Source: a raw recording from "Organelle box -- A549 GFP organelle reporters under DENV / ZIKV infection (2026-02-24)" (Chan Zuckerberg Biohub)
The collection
Live A549 human lung adenocarcinoma cells, each well carrying one GFP-tagged organelle marker, were imaged in 3D every 6 h on a spinning-disk confocal under four conditions: two uninfected replicate wells, one Dengue-infected and one Zika-infected. With this marker there are 9 Zika fields (well D2), 9 Dengue fields (C2) and 17 uninfected fields (A2, B2). Fields of one well may overlap and are not independent replicates.

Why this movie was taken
It is one field of the Zika-exposed well D2, not chosen for what it shows. Left panel: GFP-tagged TOMM70, marking the mitochondrial outer membrane (maximum projection, possibly not the cells' whole depth; reduced in size, gamma 0.7, fixed contrast, brightest parts can saturate). Right panel: label-free phase of the same field, one plane. 0.352 µm per pixel. Only 4 frames, at 0, 6, 12 and 18 h after the first frame; filming began a few hours after virus was added, dose not given. No channel reports which cells are infected. Cells can move, divide or detach unseen between frames; bleaching, drift and focus are uncorrected.

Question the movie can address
Do the arrangement, shape or brightness of the mitochondrial signal, or the cells' number and appearance in phase, change over 18 h in a Zika-exposed well, and does any change differ from that in uninfected or Dengue wells?

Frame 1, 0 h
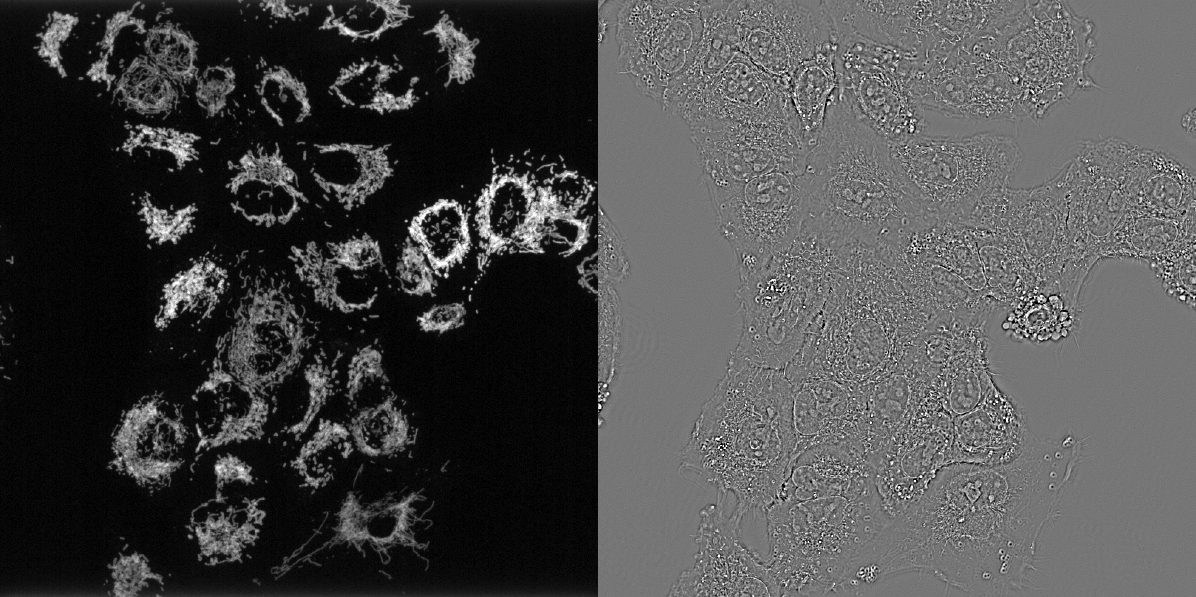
These A549 lung epithelial cells depend on mitochondria that continually fuse, divide and travel along microtubules. TOMM70 sits in the outer membrane as a receptor of the TOM import machinery, receiving chaperone-bound precursor proteins, and in other work it also supports antiviral signalling through MAVS (PMC7583919). Zika replicates on remodelled ER, which touches mitochondria. Published studies report fragmentation in neural cells or elongation in liver cells after Zika (PMC7785723), so the experiment asks whether mitochondrial shape, placement or TOMM70 level shifts as infection proceeds.

At this point, already a few hours after virus addition, most cells look healthy: they lie flat in a cohesive island with clear nuclei and nucleoli in phase. Their mitochondria gather around or to one side of the nucleus, mostly as short rods and threads, while one spread cell at the lower edge extends long tubules into its periphery. TOMM70 is at least 2.5 times brighter in a cluster at one side of the island than in that spread cell, which could reflect unequal tagged-protein expression or densely packed mitochondria in thicker cells. One compact cell at the island's margin is covered in blebs or vesicles, with its mitochondria drawn into a tight ring, and a few neighbours carry milder beading along their free edges. Uninfected wells already contain equally beaded cells at this time, so the appearance belongs to the culture and need mean neither infection nor death. Nothing here identifies infected cells, so this diversity is the baseline.

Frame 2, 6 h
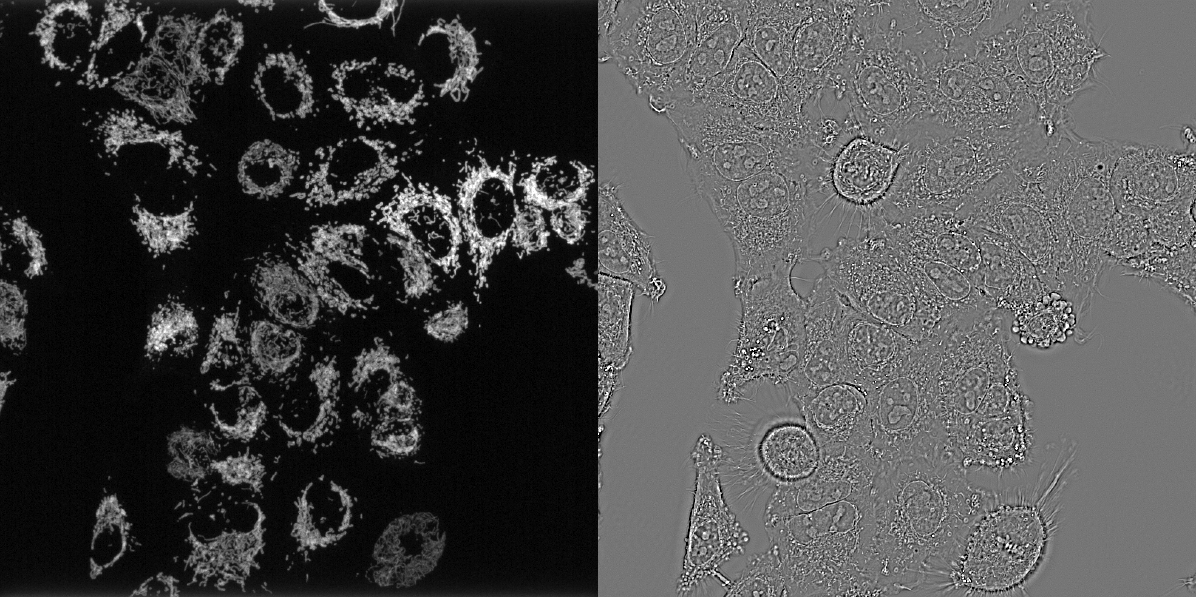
The population is still cycling and moving. Three cells have rounded up, with smooth edges and radiating retraction fibres, which fits mitotic rounding better than virus-induced death. One is probably the lower spread cell. Condensed bars, probably chromosomes, now show in phase at the middle of its body, within a hole that mitochondria do not enter. Its long peripheral tubules have been drawn in, yet the mitochondria still look like fine, curled threads rather than fragments. In other dividing cells, CDK1–cyclin B drives DRP1-dependent fission, but extensive fission is not evident in this one. In a second, a slit divides the mitochondria, and in the third they ring a large empty centre, as expected if chromosomes or spindle exclude them. TOMM70 is a quarter to two-fifths dimmer than in their probable precursors; taller cells incompletely captured, or mitochondria spread through a larger depth, could explain this.

Where one large cell with a broad, dim network lay, two smaller neighbours have matching dim TOMM70, so they are probably its daughters. Several interphase cells now have somewhat shorter, more separate mitochondria, but this is uneven and could be ordinary fission or infection. At the lower left, a cell has retracted into a spindle and bears blebs along one side. The blebbed marginal cell remains attached with clumped mitochondria, so blebbing has not led to detachment. The bright cluster persists, favouring stable expression differences. No Zika-specific change is evident.

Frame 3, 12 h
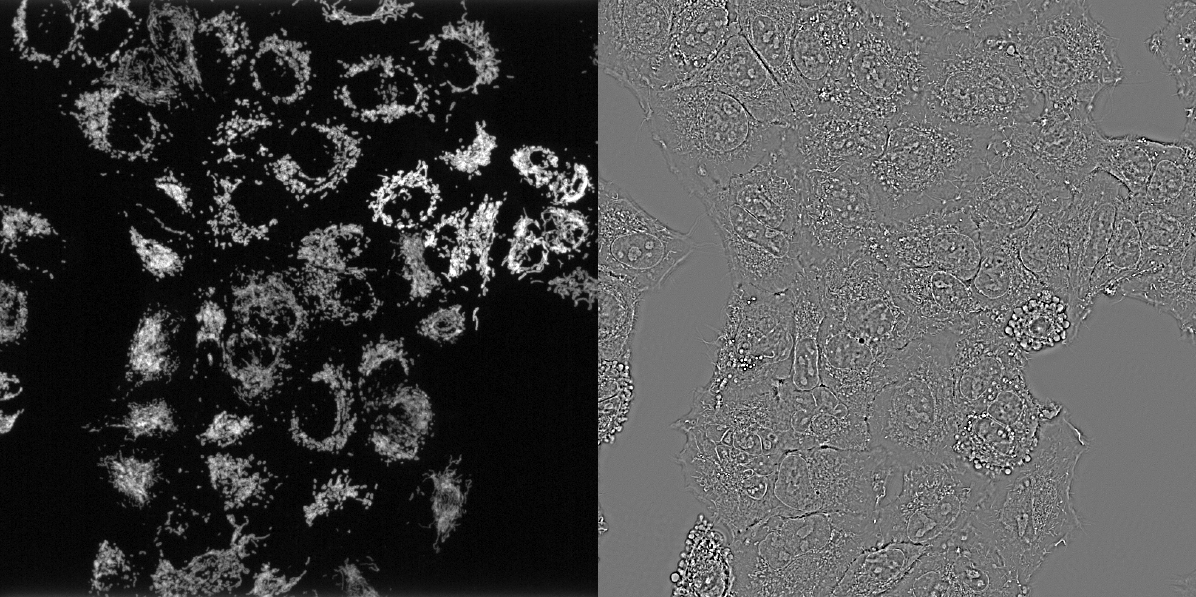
The cells that had rounded up at 6 h appear to have finished mitosis. No smooth, rounded cells remain, and flat cells now occupy their places, supporting the earlier reading. The lower one probably left the spread cell with dim threads now at that margin. At the lower-left site two spread cells have taken over, and TOMM70 there has regained its pre-division brightness, so the dimming was temporary.

Those two lower-left cells look abnormal. Between them they hold at least six rounded bodies of unequal size, several with nucleolus-like spots and edged like a nuclear envelope, where neighbours have one oval nucleus. They are probably lobed or fragmented nuclei after faulty chromosome segregation, although vacuoles or engulfed material could look similar. Zika raises the frequency of multipolar divisions and micronuclei in neural progenitors (PMC5180086), but A549 is a cancer line, and an uninfected field also contains a cell with several nucleus-like bodies.

The spindle-shaped cell at the lower left, blebbed along one side at 6 h, is now covered in bright vesicles or blebs, and beading has spread over a right-margin cell whose group already showed it. The first blebbed cell still keeps its mitochondria in a compact ring. Uninfected wells contain similar cells, so this is not evidence of viral damage.

Several intact cells carry short, bead-like mitochondria, including one in the bright cluster that had longer threads. Pieces under about 2 µm rise from roughly 13% of the mitochondrial area at 0 h to 19%, suggesting more fission or less fusion, yet neighbours keep networks. Infection is possible but untested.

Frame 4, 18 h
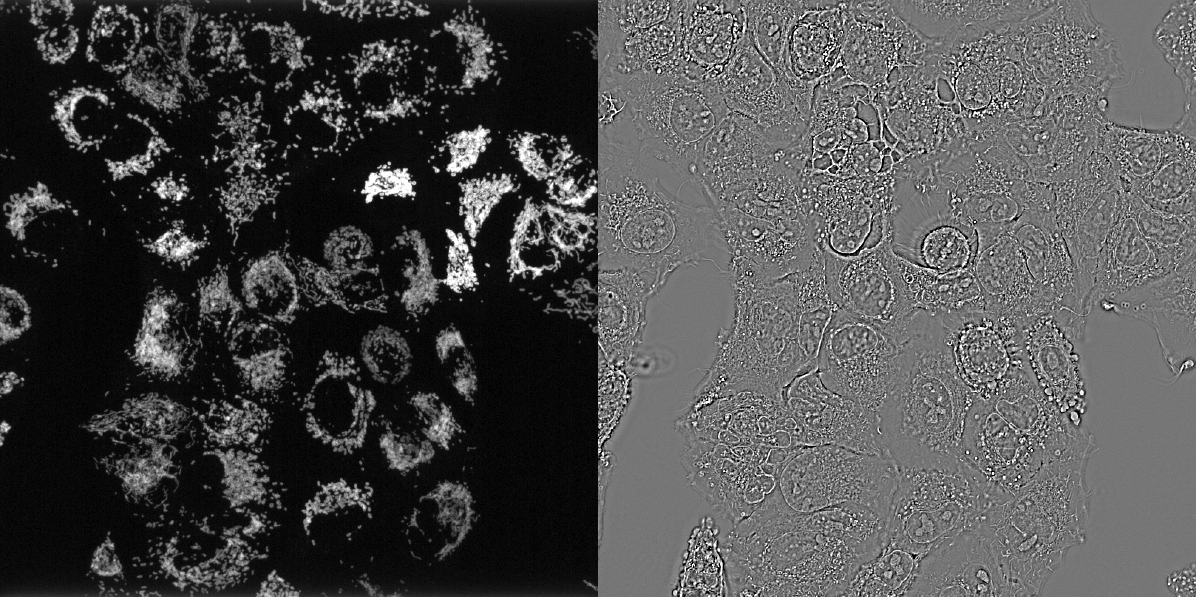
At 18 h, large clear compartments have appeared in the upper-middle island, in or between two or three adjoining cells where flat cells lay at 12 h. They are angular, share thin walls, and press against several rounded bodies with nucleolus-like spots, so more than one nucleus or nuclear lobe is crowded there; a neighbouring cell has a clear crescent beside its nucleus. Zika produces ER-derived vacuoles in other work (PMC6971992), but spaces between retracting cells, swollen endosomes or engulfed material could look similar, and nothing here labels them. Local mitochondria are short and scattered but not lost. The multiple rounded bodies at the lower left persist from 12 h, so these cells have survived with them.

The bright cell whose mitochondria ringed its nucleus probably now holds them in a dense clump on one side. Minus-end-directed transport or cell-shape change could do this; its higher TOMM70 signal, partly saturated, may simply reflect packing. Uninfected fields also contain bright cells with one-sided clumps, so this arrangement does not require virus. Neighbours retain threads and networks, so no uniform mitochondrial collapse has occurred.

A newly rounded, smooth cell with radiating fibres suggests division continues. The first blebbed cell's place is empty. About 13 µm away lies an elongated, beaded cell with a clear nucleus and the same TOMM70 brightness, so the cell probably moved and respread; a second compact beaded cell nearby is dimmer and a less likely match. Uninfected fields show no compartments as large as those in the upper island.

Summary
Mitochondria in these A549 cells balance fusion, fission and microtubule transport, while TOMM70 on their outer membrane receives imported precursors. At 0 h most cells were flat and cohesive, with perinuclear rods and threads and a few long tubular networks, and TOMM70 brightness differed at least 2.5-fold between cells. By 6 h three cells had rounded, with dimmer mitochondria excluded from a central region; condensed chromosomes were probably visible in one. By 12 h flat cells occupied their places, so these were probably divisions. One such site then held two cells with several rounded, nucleus-like bodies, probably after faulty segregation, which persisted to 18 h. Another smooth, rounded cell at 18 h suggests that cycling continued, and the cell-covered area rose from about 70% to 86% through division, spreading and probably migration. Short mitochondrial pieces (under about 2 µm) rose from about 13% to 20% of mitochondrial area, mostly by 12 h and unevenly. Beaded or blebbed cells were present from 0 h and more strongly so at 12 h. At 18 h large clear compartments appeared in the upper-middle island, and several bright cells held mitochondria in dense clumps while neighbours kept threads. Widespread mitochondrial collapse or cell loss did not occur.

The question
Partly. Change over time is visible: shorter or clumped mitochondria in some cells, multiple nucleus-like bodies (12 h) and large clear compartments (18 h). Typical TOMM70 brightness stayed steady; only the brightest tail rose, which packing and saturation can explain. Three uninfected fields, one Dengue and one more Zika field give a limited comparison. All became more crowded, so growth was not visibly arrested. Short pieces rose more in this field (13 to 20%) than in uninfected fields (11–13% to 13–16%), Dengue (12 to 15%) or the other Zika field (14 to 17%), so the excess is small and not consistent across the Zika well. Beaded cells and one-sided bright clumps occur without virus, and one uninfected cell also had several nucleus-like bodies. Clear spaces as large as those here were not seen in the uninfected fields viewed, but they affect only a few cells. With no infection marker, few fields and 6 h gaps, nothing can be assigned to Zika; in other work Zika damage to A549 cultures was most pronounced about three days after infection (PMC9431523), so this window may be early.

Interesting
1. Bright cells at the right of the island move from rings and rods (0–6 h) to dense clumps (one by 12 h, several by 18 h), while a bright neighbour keeps thick tubules. Similar clumps in uninfected wells favour expression or cell shape over infection. Excess tagged TOMM70 might tether mitochondria. Score clumping against expression in every well, with viral envelope staining and an untagged mitochondrial dye.

2. A blebbed marginal cell with compact mitochondria persists from 0 to 12 h, then probably respreads by 18 h. Blebbing may be a reversible state of these cultures, since uninfected wells show it too. Identity is uncertain. Film every 10 minutes with caspase and membrane-integrity reporters.

3. Cells standing where one rounded at 6 h contain several nucleus-like bodies by 12 h, and crowded nuclear lobes lie among the clear compartments at 18 h. Faulty mitosis, cell fusion, vacuolation or gaps between retracting cells could explain these. The structures are clear, their origin is not. Image DNA, ER and plasma-membrane markers in 3D with viral antigen, and compare their frequency with that in uninfected wells.

